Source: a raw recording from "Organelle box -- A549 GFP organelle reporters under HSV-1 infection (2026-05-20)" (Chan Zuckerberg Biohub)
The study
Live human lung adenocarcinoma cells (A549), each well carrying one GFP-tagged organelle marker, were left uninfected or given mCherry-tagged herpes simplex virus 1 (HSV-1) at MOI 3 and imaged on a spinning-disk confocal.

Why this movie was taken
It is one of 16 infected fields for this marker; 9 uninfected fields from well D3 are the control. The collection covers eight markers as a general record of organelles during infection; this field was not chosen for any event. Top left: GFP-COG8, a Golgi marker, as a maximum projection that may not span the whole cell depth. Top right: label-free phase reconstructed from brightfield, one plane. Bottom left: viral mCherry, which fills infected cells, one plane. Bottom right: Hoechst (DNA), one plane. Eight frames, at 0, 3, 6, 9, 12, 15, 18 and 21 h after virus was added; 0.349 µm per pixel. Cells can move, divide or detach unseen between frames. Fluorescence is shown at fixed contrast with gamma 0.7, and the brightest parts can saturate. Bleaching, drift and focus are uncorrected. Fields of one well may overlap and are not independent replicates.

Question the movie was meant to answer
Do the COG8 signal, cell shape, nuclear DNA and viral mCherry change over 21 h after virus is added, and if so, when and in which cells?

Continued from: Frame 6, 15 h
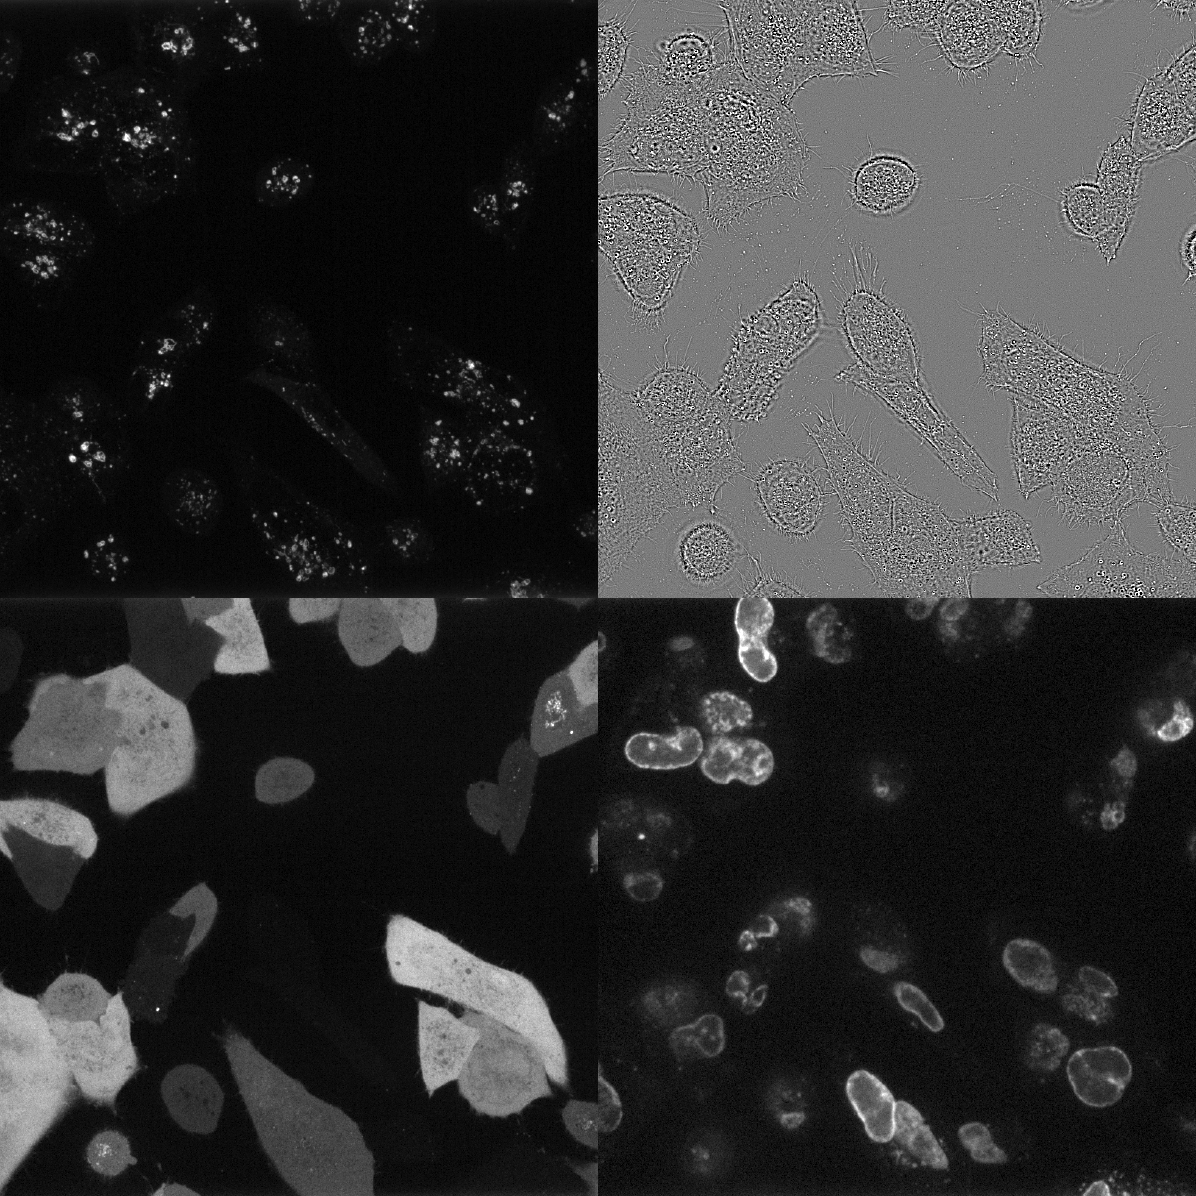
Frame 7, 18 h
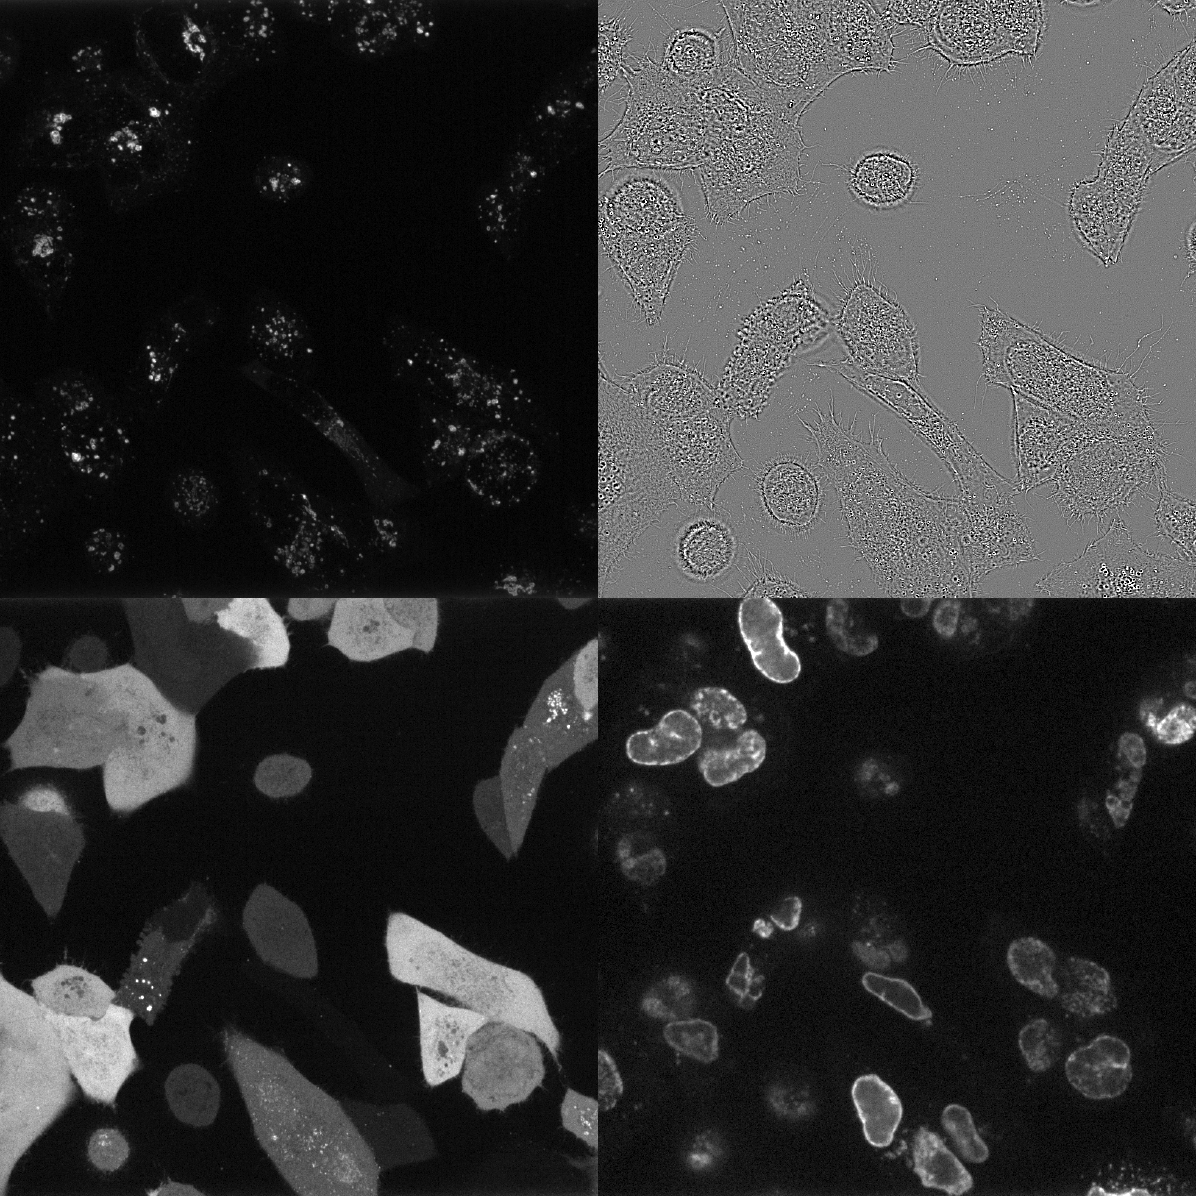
Late infection is now resolving the ambiguous cells. The large central cell has begun accumulating mCherry, and so has the small upper-left cell that rounded by 15 h, so their shape changes did precede detectable reporter. In the central cell, COG8 has gone from haze to many puncta, probably dispersed Golgi fragments. The spindle cell below it is only weakly mCherry-positive, despite peripheral Hoechst, no compact Golgi and a cell-filling COG8 haze, so its infection may be progressing with little reporter.

Neighbours mostly remain separate. The upper-left pair still differs almost twofold across a sharp step, as at 15 h, with both cells slowly brightening. At upper right, the narrow cell has risen to the level of the cell above it, but its outline is still visible and its own neighbour stays dimmer, so matching brightness alone does not show fusion. The left-central pair also keeps a sharp dim oval beside brighter cytoplasm, which suggests overlap or wrapping, not mixing. At the left edge the bright first-wave cell has rounded into a cap as the dimmer cell takes over its footprint.

Bright mCherry puncta, first clear at 12 h in one cell, now mark several more, including the large bottom cell. They do not coincide with COG8 puncta, so they are unlikely to be Golgi fragments and may be lysosomes. Reporter-excluding vacuoles have enlarged in the lower-right triangular cell and the lower-left group, suggesting continuing endomembrane disruption.

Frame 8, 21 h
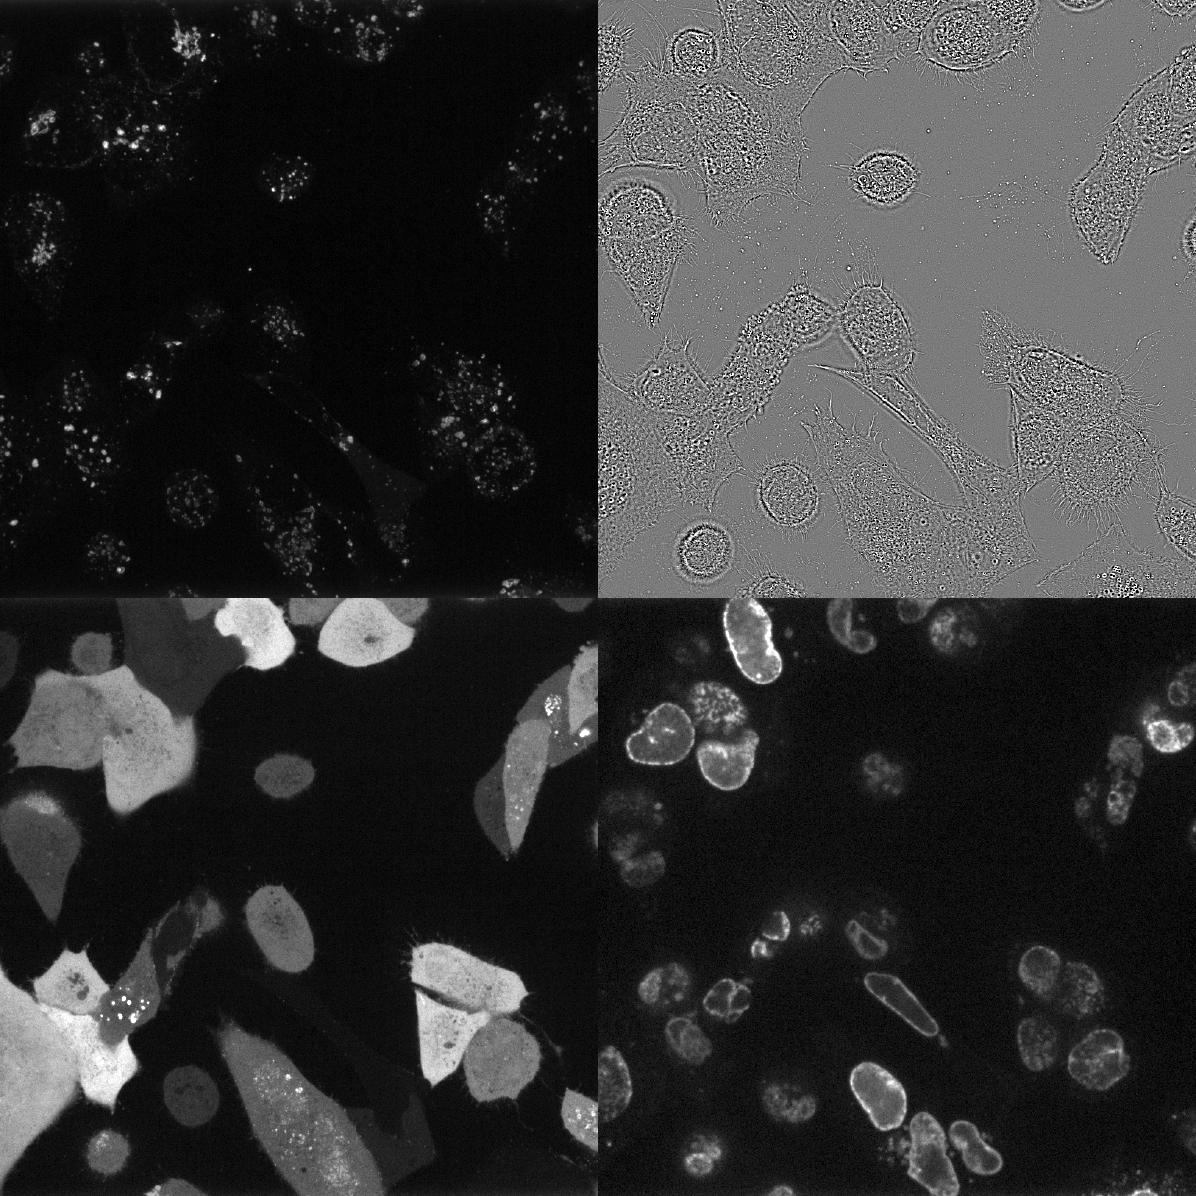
The late infection is still advancing mainly as separate cells, without obvious lysis. Late starters are still rising: the central cell's mCherry has roughly doubled since 18 h, and the small rounded upper-left cell has brightened too. Several first-wave cells have instead nearly levelled off, probably because synthesis is slowing or balanced by turnover. The spindle cell stays weakly positive without further increase, with Hoechst along its stretched nuclear rim; it may be at a stalled or poorly expressing stage of infection.

At upper right, the narrow cell has nearly doubled its mCherry while the cell above has not changed, and a strong step divides them, so they do not share cytoplasm. The left-central pair also keeps sharp internal boundaries.

The lower-right elongated cell has shortened, leaving a thin trailing fibre, probably as adhesions fail under continuing actomyosin tension. Its neighbour's vacuoles have not clearly grown further, so that swelling is not steadily progressive. In the left-central cell, mCherry puncta are larger, consistent with reporter collecting in lysosomes or aggregates. COG8 remains mostly punctate, with no ribbon recovery; a few coarse clusters persist.

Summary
At 0 h, A549 cells keep the Golgi as compact juxtanuclear clusters or ribbons, adhere broadly and contain textured interphase chromatin. HSV-1 delivers its genome to the nucleus, so each host cell changes at its own pace, probably depending on genome dose and how early transcription starts.

No cell shows viral mCherry at 0 h, and three are barely above background at 3 h. About five clearly express it at 6 h, many more at 9 h and most by 12 h. Several first-wave cells nearly level off from 15 to 18 h while late starters still brighten at 21 h. As expression spreads, the Golgi breaks into COG8 puncta without ribbon recovery: separate COG8 objects rise about fivefold and total COG8 signal falls by more than half. Hoechst moves to the nuclear rim or clumps around dim spaces, probably as viral replication compartments displace chromatin, as described elsewhere (PMC6832731). Many cells contract from 6 h, leaving retraction fibres, but some spread again, and most remain attached at 21 h without obvious lysis. One lower-right pair very probably fused by 9 h and the upper-left cell probably did by 6 h; most other neighbours keep sharp mCherry boundaries.

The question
Yes, all four change, but asynchronously. The 0 and 6 h frames show mCherry appearing in a minority, with Golgi loosening and rim Hoechst in some of those cells. The 12 h frame shows expression and COG8 dispersal in most cells; 15 and 21 h show both persisting. Contraction and some Golgi loosening preceded clear mCherry, notably in the large central cell, which shrank and lost its cluster by 15 h and was clearly positive at 18 and 21 h. Two uninfected fields kept compact Golgi and textured nuclei through 21 h, closed their gaps and gained nuclei, with COG8 signal falling at most about a fifth; a second infected field repeated the COG8 breakup. Time, imaging and bleaching alone therefore do not explain the changes, although one control well cannot exclude well-to-well differences. Three-hour gaps prevent exact ordering or tracking every cell, and single-plane Hoechst could exaggerate hollowing.

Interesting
1. Chromatin margination and reporter level are uncoupled. The spindle cell is only weakly positive (about one-seventeenth of the central cell at 21 h) and the broad cell at the upper edge stays dim, yet both have rim-bright nuclei from 12 to 21 h; the upper cell keeps a coarse COG8 cluster. Replication may proceed with weak reporter output, or infection may have stalled. I am confident of the mismatch, not the cause; stain ICP4, ICP8 and viral DNA in the same cells.

2. COG8 in the central cell goes from a compact cluster at 12 h to haze at 15 h, then puncta at 18 and 21 h. COG8 may leave Golgi membranes before rebinding fragments. In fibroblasts, Golgi fragmentation was a very late stage (PMC7948757), whereas here dispersal came before clear reporter. Confidence is moderate for the sequence and low for mechanism; image COG8 with a Golgi membrane protein every few minutes in z-stacks.

3. The long upper-right cell apparently divided between 6 and 9 h, before detectable reporter, giving small cells of which one has several small nuclei; both later expressed mCherry. In other work, most infected cells that divided became non-permissive (PMC5750403). Confidence in division is moderate, because nobody saw mitosis here; use a histone label at short intervals.

4. Some cells develop bright mCherry puncta from 12 h, separate from COG8, and others mCherry-excluding vacuoles, suggesting lysosomal reporter and swollen endosomes. The structures are clear but their identities are guesses; add LAMP1 and Rab7 markers, and test bafilomycin.

